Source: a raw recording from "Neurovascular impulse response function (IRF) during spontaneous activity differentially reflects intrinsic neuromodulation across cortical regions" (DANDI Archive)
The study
The authors image the dorsal cortex of awake, head-fixed mice during spontaneous activity and ask whether the coupling between neuronal activity and haemodynamics depends on neuromodulators. Pupil, whisking and body movement track arousal.

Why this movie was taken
It is one resting-state recording of many, not chosen for what it shows; it may be uneventful. A male Thy1-jRGECO1a mouse is viewed through windows over both hemispheres, anterior up (possibly rotated or mirrored), without stimulus. Left: neuronal calcium (jRGECO1a). Middle: norepinephrine (GRAB-NE). Right: total haemoglobin (blood volume, from reflectance). All show the same field as change from each pixel's clip median; brighter is more. The 54 s excerpt has 181 frames, about 0.3 s apart; in the middle and right panels every other frame is interpolated. Maps were corrected for haemoglobin absorption, masked and smoothed; vessel artefacts can remain, motion and bleaching were not corrected, and single cells are not resolved. Scale not recorded. Logged pupil diameter is 35-39% of eye diameter until 18 s, lowest (28%) at 28-30 s and highest (40%) at 50-52 s; movement is largest at 14-16 and 48-50 s.

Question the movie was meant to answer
How do calcium, norepinephrine and blood volume vary over space and time at rest, and how do they relate to each other and to arousal?

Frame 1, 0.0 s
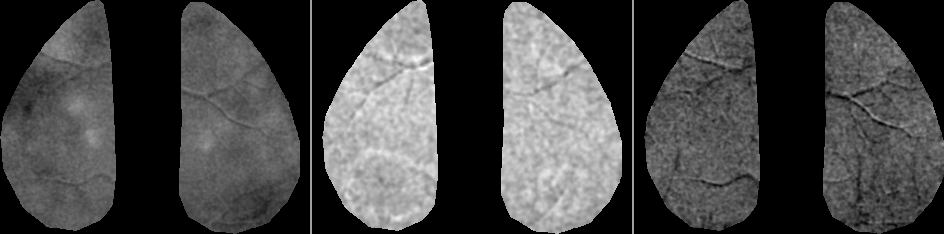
The system is the dorsal cortex of an awake mouse and its blood supply. jRGECO1a, driven by Thy1 mainly in pyramidal neurons, reports summed calcium from their cell bodies and neuropil. GRAB-NE, a receptor-based sensor, reports extracellular norepinephrine, released by widely branching locus coeruleus axons. Total haemoglobin tracks blood volume as pial and penetrating vessels change calibre. From other work, local activity dilates arterioles within about one to two seconds, whereas norepinephrine can constrict them and rises with arousal. The recording asks how these influences combine without a stimulus.

The cortex appears to start in a relatively aroused state: norepinephrine is high almost uniformly across both hemispheres, as expected from a diffuse projection, and the logged pupil is fairly wide. Blood volume is low nearly everywhere, which fits noradrenergic constriction, though one frame cannot show cause, and uncorrected bleaching could inflate early GRAB-NE. Pyramidal activity is instead patchy: two medial foci are active in one hemisphere, with a fainter medial patch in the other, while lateral cortex is quieter. These foci have no obvious blood-volume counterpart yet, perhaps because the vascular response lags. Paired light-dark vessel edges probably reflect slight brain motion rather than vessel responses.

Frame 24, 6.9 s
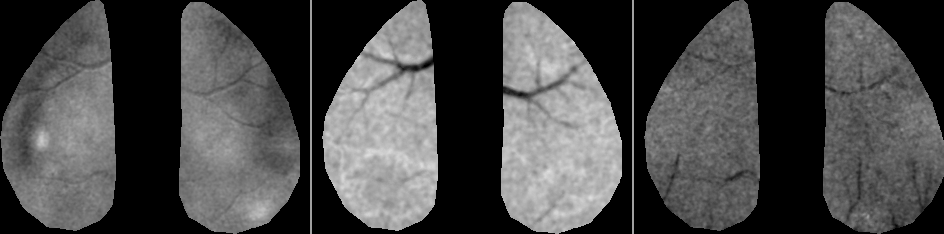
Pyramidal networks fire in brief, shifting episodes that end in a strong burst at 6.0-6.6 s, while norepinephrine dips and recovers across the whole cortex. jRGECO1a rises across medial cortex of both hemispheres at 2.1-2.7 s, probably through shared callosal or thalamic drive, and has faded by 3.3 s. Blood volume is then raised at 3.0-3.6 s, most in the central cortex that fired, as expected if activity dilated local arterioles. An earlier rise, at 1.8 s, has no clear neuronal precursor. At 6.0 s lateral cortex of one hemisphere fires hardest, with a weaker lateral patch opposite. By 6.3 s nearly all cortex is active, about 3.4% above its median, and by 6.9 s only small foci remain, one of them lateral at a site active at 2.4 s.

GRAB-NE peaks at 6.6 s, above its starting level, which argues against bleaching alone explaining its early fall. Blood volume is at its lowest then, 1.4 uM below median, compatible with noradrenergic constriction, and is already rising at 6.9 s. However, a bright posterior ring in GRAB-NE at 6.6 s and large vessels reversing from bright to dark probably reflect residual haemoglobin absorption, so part of this opposition may be optical.

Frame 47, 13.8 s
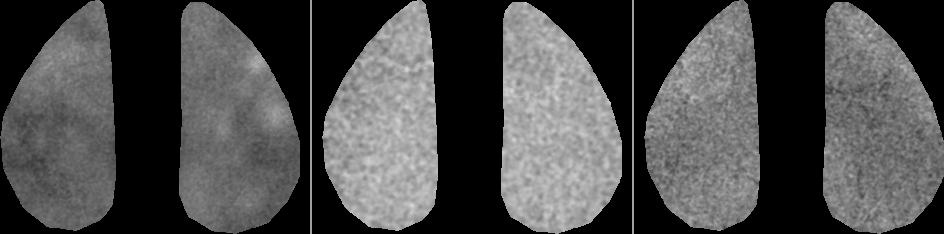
Blood vessels fill across the whole cortex after the strong burst, and pyramidal activity then shifts to lateral and anterolateral cortex just before the logged movement bout at 14-16 s. Blood volume swings from well below its median at 6.6 s to 1.3 uM above it at 7.8 s, about 1.5 s after the burst peaked. The filling is nearly uniform and does not favour the lateral cortex that fired hardest. GRAB-NE falls at the same time, so release from noradrenergic constriction may contribute.

jRGECO1a rises along the lateral border of both hemispheres at 10.2 s, appears in paired anterolateral foci at 11.4 s, and peaks at 12.9 s over frontal and anterolateral cortex, strongest in one hemisphere. It has mostly faded by 13.8 s, when blood volume is slightly higher in frontal and anterolateral cortex of that hemisphere, a plausible local dilation. The region may be sensorimotor, perhaps preparing movement, but no area borders are visible.

Larger cortex-wide swings overlie this: blood volume is high at 7.8 and 11.4 s when GRAB-NE is low, and lowest at 10.2 s when GRAB-NE is high. This opposition fits noradrenergic constriction, but a bright posterior ring in GRAB-NE at 10.2 s points to residual absorption too. The pupil stays wide, so these swings do not follow slow arousal.

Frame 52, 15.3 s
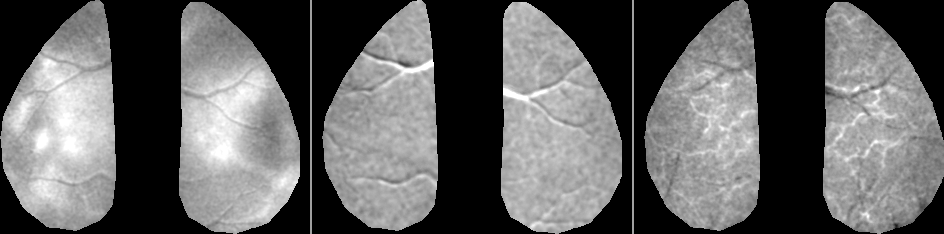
The cortex enters a movement-linked active state, and its surface vessels probably dilate in response. As the logged bout begins, jRGECO1a rises across most of both hemispheres within one frame at 14.1 s, weakens at 14.7 s and strengthens again at 15.3 s. The second episode spares frontal cortex and has compact foci, probably sensorimotor assemblies driven by motor commands and sensory feedback, while a lateral patch in one hemisphere stays quiet. Motion accentuates vessel edges but cannot easily explain this broad rise.

Blood volume is lowest at 14.4 s. By 15.0 s fine branching vessels brighten over central cortex, becoming clear bilaterally at 15.3 s. They are probably pial arterioles dilating about a second after pyramidal firing, though interpolation blurs this timing. Individual vessels are now seen filling over the cortex that fired, which adds to the regional match at 3.0-3.6 s in supporting activity-driven dilation.

GRAB-NE dips at 14.4 s, peaks at 15.0 s and falls again, so the opposition to blood volume I described earlier does not hold here. Bright large vessels in GRAB-NE remain probable absorption or motion artefacts.

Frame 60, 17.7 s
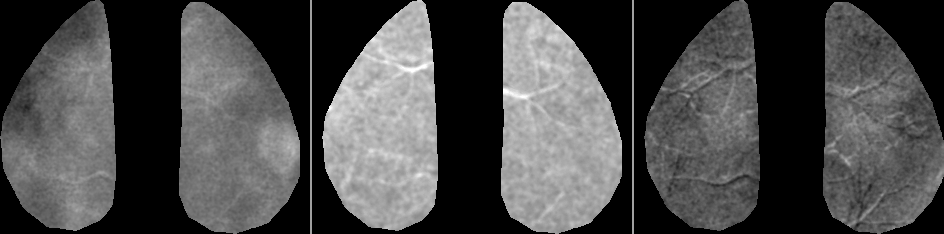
The vascular response to the movement-linked firing builds, spreads and ends quickly. After a brief lull at 15.9 s, jRGECO1a reaches its highest mean so far at 16.2 s, about 4.2% above median and strongest in central cortex, then declines by 16.8 s. Blood volume rises with it: probable pial arterioles keep brightening, and by 16.2-16.8 s the tissue between them brightens too, probably as smaller arterioles and capillaries fill. Frontal cortex and the quiet lateral patch gain less, so the response matches where neurons fired. This strengthens the case for activity-driven dilation.

GRAB-NE is lowest at 15.6 s and climbs while the vessels are still filling, so rising norepinephrine does not stop this dilation. Blood volume then collapses between 16.8 and 17.4 s, from 2.0 to 0.1 uM, while GRAB-NE gains little more on its way to a high, nearly uniform level at 17.7 s. Norepinephrine may be helping to constrict vessels, but the fading of neuronal drive after 16.2 s explains the timing as well. Dark posterior rings in GRAB-NE during the filling suggest that residual absorption lowered it then.

Meanwhile a lateral assembly fires in one hemisphere at 17.4 s, with a weaker counterpart opposite that outlasts it at 17.7 s.

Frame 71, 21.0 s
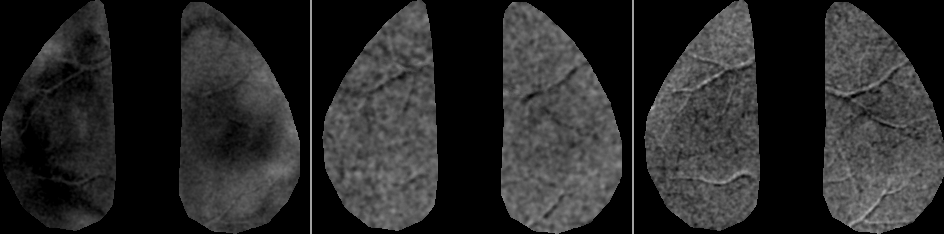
The cortex probably begins leaving its movement-linked active state as the logged pupil starts to narrow after 18 s. GRAB-NE falls across both hemispheres between 18.3 and 19.2 s, partly recovers by 20.4 s and is low again at 21.0 s, so norepinephrine is fluctuating on its way down.

Pyramidal activity becomes uneven and then alternates abruptly. The quiet lateral strip deepens at 18.3 s, scattered assemblies fire at 19.2 s, and by 19.8 s jRGECO1a rises in frontal, lateral and posterior cortex, mostly in one hemisphere. Central cortex falls sharply on both sides at 20.4 s, frontal and lateral cortex fire strongly on both sides at 20.7 s, and at 21.0 s nearly all cortex is quiet, deepest in one hemisphere. Shared pauses are known from quiet wakefulness, when weaker neuromodulation lets networks synchronise. Because jRGECO1a half-decays within about 0.2 s in Thy1 lines [PMC6181368], frames 0.3 s apart cannot give the true rate of this alternation.

Blood volume is low with GRAB-NE at 19.2 s and rises with it at 20.4 s, so neither constriction nor mirrored absorption explains every swing. At 21.0 s it stays slightly higher in frontal and outer cortex than centrally, roughly matching the preceding activity and suggesting local coupling.

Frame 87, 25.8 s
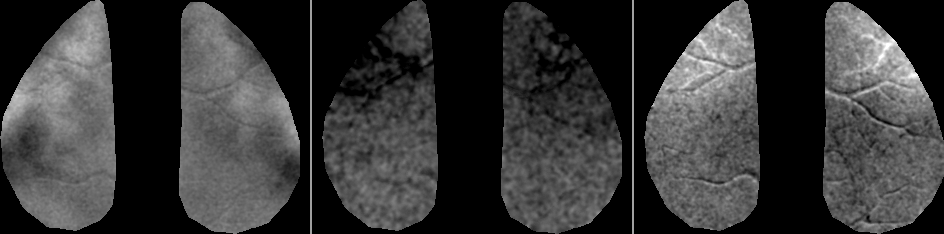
Pyramidal networks alternate between silence and firing, region by region, as arousal wanes towards the narrowest logged pupil at 28-30 s. After a patchy rebound at 21.3 s, silence is deepest at 22.5 s in the frontal and anterolateral cortex of one hemisphere. The lateral borders fire at 22.8 s, and central and posterior cortex on both sides at 23.4 s while the anterolateral borders stay quiet. At 24.0 s frontal and anterolateral cortex is deeply silent bilaterally, and one frame later, at 24.3 s, the same regions fire strongly and outlast central cortex at 24.9 s. This back-and-forth fits networks taking turns better than a single wave moving forward.

At 25.8 s blood volume is about 1.3 uM higher in frontal and anterolateral cortex than centrally, and fine vessels stand out there. This is about 1-1.5 s after those neurons fired, strong regional evidence for activity-driven dilation. The high blood volume at 22.2-22.5 s, also strongest frontally, may be a delayed answer to the firing at 20.7-21.3 s or a release from constriction as GRAB-NE falls to its lowest so far.

GRAB-NE falls cortex-wide at 22.2 and 25.8 s. The frontal part of the second drop mirrors blood volume and so is probably residual absorption rather than local norepinephrine loss.

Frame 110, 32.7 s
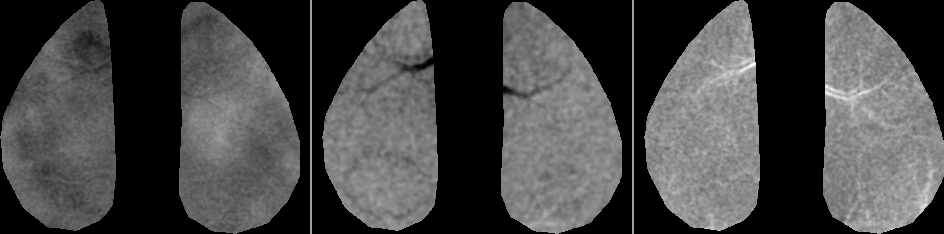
Blood volume surges and norepinephrine stays near its trough as arousal wanes towards the narrowest logged pupil at 28-30 s. At 26.4-27.0 s blood volume is high across both hemispheres while GRAB-NE is about 2% below median, lowest anteriorly. Vessels may be dilating both after the frontal firing near 24.3 s and as noradrenergic constriction is released. Patchy texture and dark posterior rings in both hemispheres suggest residual absorption exaggerates the GRAB-NE dip. The surge is over by 28.2 s.

Pyramidal networks keep firing in episodes despite low arousal: frontal and anterolateral assemblies fire bilaterally at 29.4 s and the lateral borders at 30.0 s, and they are quiet by 30.3 s. At 30.6-31.2 s blood volume is about 0.4 uM higher frontally than centrally, a small rise at the delay seen before, so local coupling is weak here rather than absent. Medial cortex of both hemispheres then fires at 32.1 s.

GRAB-NE rises at 30.0 s, slips back at 30.6-31.2 s and returns near its median by 31.8 s, perhaps as the locus coeruleus re-engages after the pupil minimum. Blood volume climbs evenly between 31.8 and 32.7 s. The medial firing may drive it, but the rise is not confined to medial cortex.

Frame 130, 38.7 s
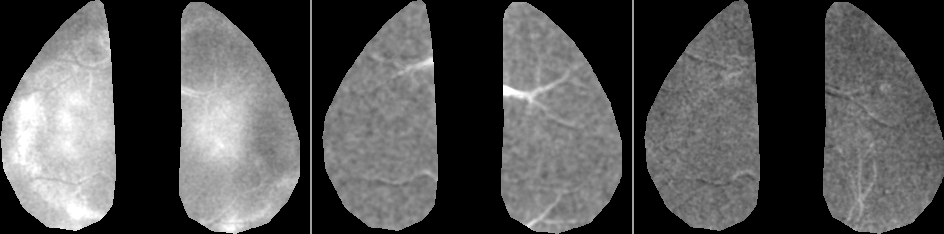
Pyramidal networks move from local, partly mirrored assemblies to broad firing as the mouse becomes more active. At 33.6 s lateral cortex in one hemisphere fires as a ring around a quieter core, and at 35.1 s the lateral borders fire on both sides. By 35.7 s paired medial foci fire at matching sites while frontal and anterolateral cortex is quiet, probably through callosal coupling or shared thalamic drive. They are gone by 36.6 s. At 38.7 s jRGECO1a rises across nearly all of one hemisphere, strongest in a lateral band, but mainly in central and posterior cortex of the other. This is not one of the two largest movement bouts, but movement at 38-40 s is nearly twice its usual level and whisking is also raised, so the firing may reflect a smaller bout of activity. GRAB-NE rises only slightly by then.

Blood volume bottoms at 34.8 s as GRAB-NE peaks, then recovers by 36.6 s as GRAB-NE falls, fitting noradrenergic constriction or mirrored absorption. No focal blood-volume rise marks the medial foci, so so small and brief an event may not recruit a visible dilation. Blood volume starts to rise at 38.7 s, too early to judge the response to the new firing.

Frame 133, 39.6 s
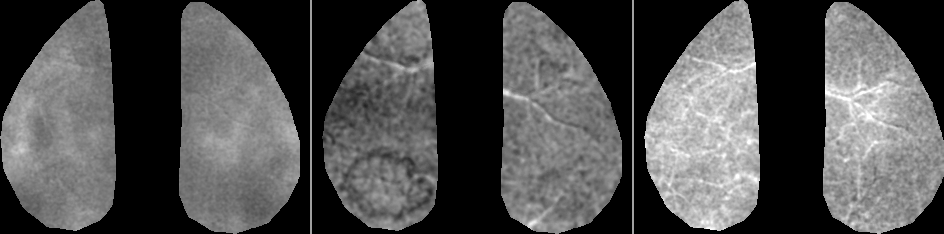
Pyramidal networks end their broad firing within about half a second, and the cortical vessels then fill, probably because the firing drove them to dilate. jRGECO1a is still high at 39.0 s, falls sharply by 39.3 s and is largely back to low levels by 39.6 s. As it fades, the peak within the lateral band moves backward, leaving a small active focus beside a quieter core, perhaps the ring-like assembly of 33.6 s.

Blood volume rises between 39.0 and 39.6 s, with 39.3 s probably interpolated. Fine branching vessels, probably pial arterioles, stand out across the hemisphere that fired most and over the other's active central cortex, while that side's quiet frontal cortex gains less. This regional match supports local coupling, although the intense lateral band has no matching blood-volume peak.

GRAB-NE falls mainly in the more active hemisphere, with a dark ring posteriorly. Locus coeruleus output is usually diffuse, so this one-sided pattern is more likely residual absorption or another optical artefact than local norepinephrine loss.

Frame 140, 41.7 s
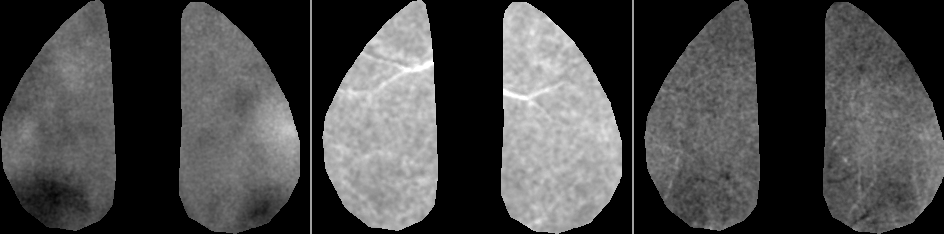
Pyramidal networks fire again and then fall silent posteriorly, so the quiet at 39.6 s was a pause rather than the end of the episode. The lateral band reignites around its quieter core at 39.9 s, and by 40.2 s jRGECO1a is high across that hemisphere and in central cortex of the other, whose frontal cortex stays quieter. Posterior cortex, possibly visual, drops out first, on both sides at 40.5 s, and is deeply silent in one hemisphere by 41.7 s, probably through shared withdrawal of thalamic or cortical drive. Elsewhere firing contracts to lateral foci. Whisking is strong at 40-42 s and the pupil is wider, so the mouse is probably more aroused.

Blood volume falls from 1.5 to 0.3 uM by 40.2 s while GRAB-NE remains low, so the later norepinephrine rise probably did not start the fall. GRAB-NE then becomes high and nearly uniform by 41.4 s, in keeping with the wider pupil. The new firing brings no overall filling about a second later, perhaps because constriction offsets it. Its pattern still shows: at 41.4 s blood volume is higher in central cortex than in frontal and posterior cortex, as the firing had been. The one-sided GRAB-NE pattern and its ring disappear by 40.8 s, supporting an artefact.

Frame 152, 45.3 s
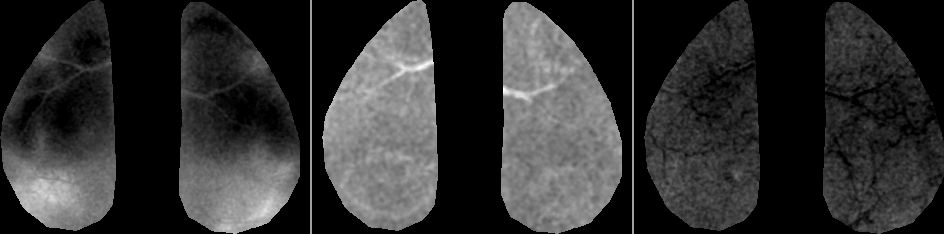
Pyramidal networks swing between frontal and posterior firing, ending with a sharp front-to-back split shared by both hemispheres. At 42.3 s anterolateral borders fire while medial cortex is quiet on both sides and posterior cortex stays silent, mainly in one hemisphere. jRGECO1a rises broadly by 42.9 s, so the posterior silence was brief. After weaker firing, anterolateral borders re-engage at 44.7 s; by 45.3 s frontal and central cortex is deeply silent, about 3% below median, while posterior, possibly visual, cortex fires. Shared thalamic or callosal drive probably aligns the hemispheres, with different networks taking turns.

Blood volume bottoms at 42.6 s while GRAB-NE is high and bright posterior rings reappear in it, so absorption contributes to their opposition. Blood volume rises at 43.5-44.1 s, about a second after the broad firing, but GRAB-NE is falling too, so neuronal dilation and release from noradrenergic constriction cannot be separated. Blood volume then drops to about 1.4 uM below median by 45.0-45.3 s while GRAB-NE stays near its median. Norepinephrine alone therefore does not explain this fall. Posterior cortex empties about 0.5 uM less than the rest, perhaps because its neurons were already more active.

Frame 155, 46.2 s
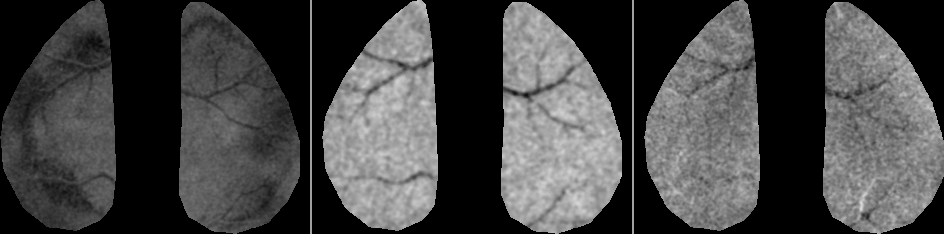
Pyramidal activity moves out of posterior cortex into central and frontal cortex, then weakens, reversing the front-to-back split of 45.3 s. By 45.6 s jRGECO1a has risen bilaterally in the silent regions while posterolateral foci still fire. At 45.9 s central cortex leads and a lateral strip stays quiet on both sides; by 46.2 s activity is low, with posterior cortex darkest where it had fired in one hemisphere. Forward-travelling activity or a handover between networks would fit equally well.

Blood volume stays at its minimum until 45.6 s and is 1.9 uM higher by 46.2 s, about a second after posterior firing. However, it rises across both hemispheres, and least in posterior cortex, so local coupling alone does not explain it. GRAB-NE rises cortex-wide at the same time, but only by about 0.3%, which is against dominant noradrenergic constriction or simple mirrored absorption. Locus coeruleus output may be increasing, though so small a change is weak evidence. The abrupt shared rise and darkened large vessels leave some artefact possible.

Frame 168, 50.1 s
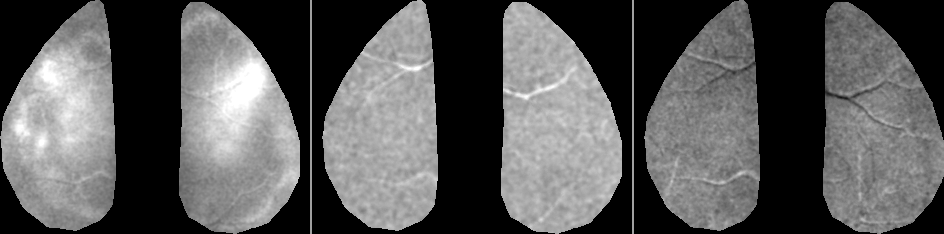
Pyramidal networks pass from patchy, largely quiet activity into their strongest firing for several seconds as the logged movement increases after 48 s. Anterolateral cortex in one hemisphere is silent at 46.8-47.4 s; frontal and anterolateral borders then fire briefly on both sides at 47.7 s and fall quiet by 48.0 s. Central cortex rises on both sides by 48.9 s, and at 50.1 s the formerly silent region fires intensely, nearly 7% above its median. The opposite hemisphere has several foci around a quieter lateral core, resembling the earlier ring. Sensorimotor assemblies, perhaps processing whisker or body feedback, could recur this way.

At 46.8 s blood volume is higher in central and posterior cortex than frontally, a plausible delayed response to the posterior firing at 45.3 s and the central firing after it. It falls by 47.4 s and then climbs to 1 uM by 48.6 s, before the broad firing begins, as GRAB-NE drops to its lowest at 48.0 s. Release from noradrenergic constriction or mirrored absorption therefore fits this rise better than neuronal drive. GRAB-NE recovers cortex-wide by 49.5-50.1 s, approaching the widest pupil, while blood volume falls. Its 46.2 s rise was not sustained before movement. The intense foci have no matching vessel filling yet, which the vascular delay would explain.

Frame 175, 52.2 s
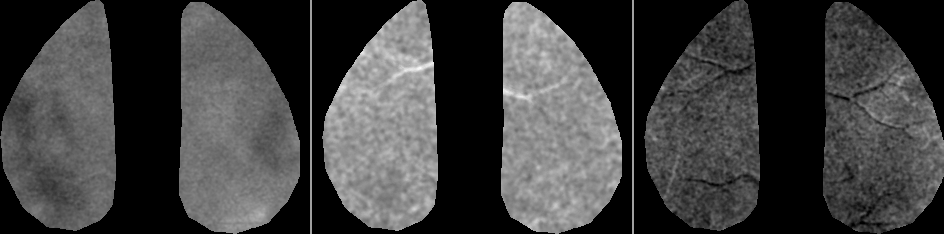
Pyramidal networks end the burst that accompanied movement, and blood vessels fill locally where one of its strongest foci had fired. jRGECO1a stays high in anterolateral and central cortex through 50.7 s, drops sharply by 51.0-51.3 s, and by 51.6 s frontal and medial cortex in one hemisphere is silent while the lateral margins on both sides still fire, as they do again at 51.9 s. Those margins are quiet by 52.2 s, near the widest pupil, so high arousal does not prevent pauses. Logged movement is still raised at 50-52 s, so the burst ends before movement subsides.

Mean blood volume hardly changes, but its pattern does. It becomes relatively higher centrally at 50.7 s, and by 51.0-51.6 s fine vessels, probably pial arterioles, brighten over the anterolateral focus that fired intensely from 50.1 s, which reaches 0.8-1.0 uM above the rest of the cortex. This delay of about a second and regional match are good evidence for activity-driven dilation, although the opposite anterolateral focus, which fired almost as hard, gains only 0.1-0.3 uM. GRAB-NE is still high at 51.0 s, so norepinephrine does not block this response. Blood volume falls broadly by 52.2 s as GRAB-NE recovers from a 51.6 s dip, compatible with constriction, but those fine vessels remain relatively filled.

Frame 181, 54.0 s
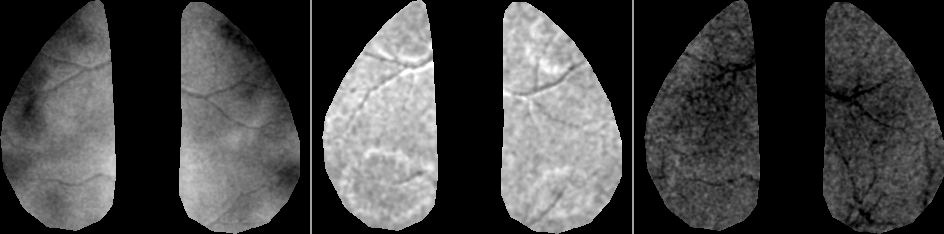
Pyramidal networks hand silence and firing between lateral and central cortex, while blood vessels empty just after the widest pupil. jRGECO1a falls along the lateral border of one hemisphere by 52.8 s, and by 53.1 s frontal cortex is quiet, mainly in that hemisphere. The silence then occupies central cortex bilaterally at 53.4-53.7 s as the lateral border fires strongly. By 54.0 s this has reversed: central and posteromedial cortex are active and the lateral border is quiet. Shared thalamic or callosal drive probably aligns the hemispheres, though the lateral burst is mostly one-sided.

Blood volume reaches its lowest here at 53.4 s, about 1.2 uM below median, and stays low at 54.0 s; the filled fine vessels fade and the branching pial vessels darken, suggesting constriction. GRAB-NE is still near its median at 53.4 s and rises only afterwards, so norepinephrine may help keep vessels constricted but did not start the emptying. Reduced neuronal drive since 51.0 s could let them relax instead. Bright posterior rings in GRAB-NE, the inverse of the dark ring seen when blood volume was high at 39.6 s, suggest that residual absorption or another optical artefact contributes.

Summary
Pyramidal networks in the awake cortex fire and fall silent in shifting episodes, over a diffuse norepinephrine-sensor signal and vessels that both may influence. Early firing was patchy, apart from a lateral burst that spread over most cortex (6.0-6.6 s) and an anterolateral one (12.9 s). Firing spread widely at the 14-16 s movement bout, peaking at 16.2 s, and probable pial arterioles filled about a second after its onset (15.0-16.8 s). Blood volume then collapsed (17.4 s).

As the pupil narrowed, activity alternated between silence (20.4, 21.0, 22.5, 24.0 s) and frontal or lateral firing (20.7, 24.3, 29.4 s), with high blood volume and low GRAB-NE at 27.0 s. Broad firing returned at 38.7-40.2 s with a smaller bout of movement and whisking. At 45.3 s posterior cortex fired while frontal and central cortex fell silent; this reversed within a second. Strong anterolateral firing accompanied the last movement (50.1-50.7 s) and fine vessels filled over one focus at 51.0-51.6 s. Blood volume was low from 53.4 s.

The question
The movie answers it partly. Calcium is regional and often bilateral but asymmetric; GRAB-NE is nearly uniform; blood volume combines cortex-wide swings with local filling, as described in mouse visual cortex [PMC4922613]. Once the cortex-wide part is removed, local blood volume follows local calcium by about 1.2 s (correlation 0.5), clearest at 15.3-16.8, 25.8, 39.6 and 51.0-51.6 s, though not after every focus (35.7 s). Cortex-wide, blood volume opposed GRAB-NE only weakly (-0.26; 10.2, 27.0 s), sometimes rose with it (20.4, 46.2 s), and at 53.4 s fell before it rose. In another recording of this mouse they rose together (0.57). Over 2 s averages GRAB-NE tracked the pupil (0.84), as noradrenergic axons do elsewhere [PMC5105162, PMC10238096], and calcium tracked movement (0.73) and pupil (0.64); blood volume did not follow the pupil (-0.06). However, a norepinephrine-insensitive mutant sensor in another mouse fluctuated almost as much and also tracked the pupil, so GRAB-NE cannot be read as norepinephrine alone. Interpolation, motion and one short excerpt prevent causal conclusions.

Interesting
1. Front-to-back alternation (45.3-46.2 s; a faster alternation at 20.4-21.0 s). Posterior firing, with silence elsewhere, passes to central and frontal cortex. It could be a travelling wave or competing networks taking turns. I am confident of the pattern, not the mechanism or the true rate. Phase maps from faster imaging over many events, with thalamic or callosal silencing, could distinguish them.

2. A lateral ring around a quieter core (33.6, 39.6-39.9 s; similar opposite at 50.1 s). It could be a recurring sensorimotor assembly with local inhibition, or weaker sensor expression in the core. My confidence is moderate. Sensory mapping, expression histology and interneuron imaging could test this.

3. Posterior GRAB-NE rings, bright when blood volume was low (0.0, 6.6, 10.2, 43.2, 54.0 s) and dark when it was high (16.2, 27.0, 39.6 s), sometimes in both hemispheres. They follow blood volume without delay (correlation 0.8), so they probably reflect imperfect absorption correction at a vascular or expression boundary. My confidence in artefact is high; the mutant sensor shows arc-like patterns too. Vessel and expression maps, and adrenergic blockade, could show how much of the cortex-wide signal shares this origin.

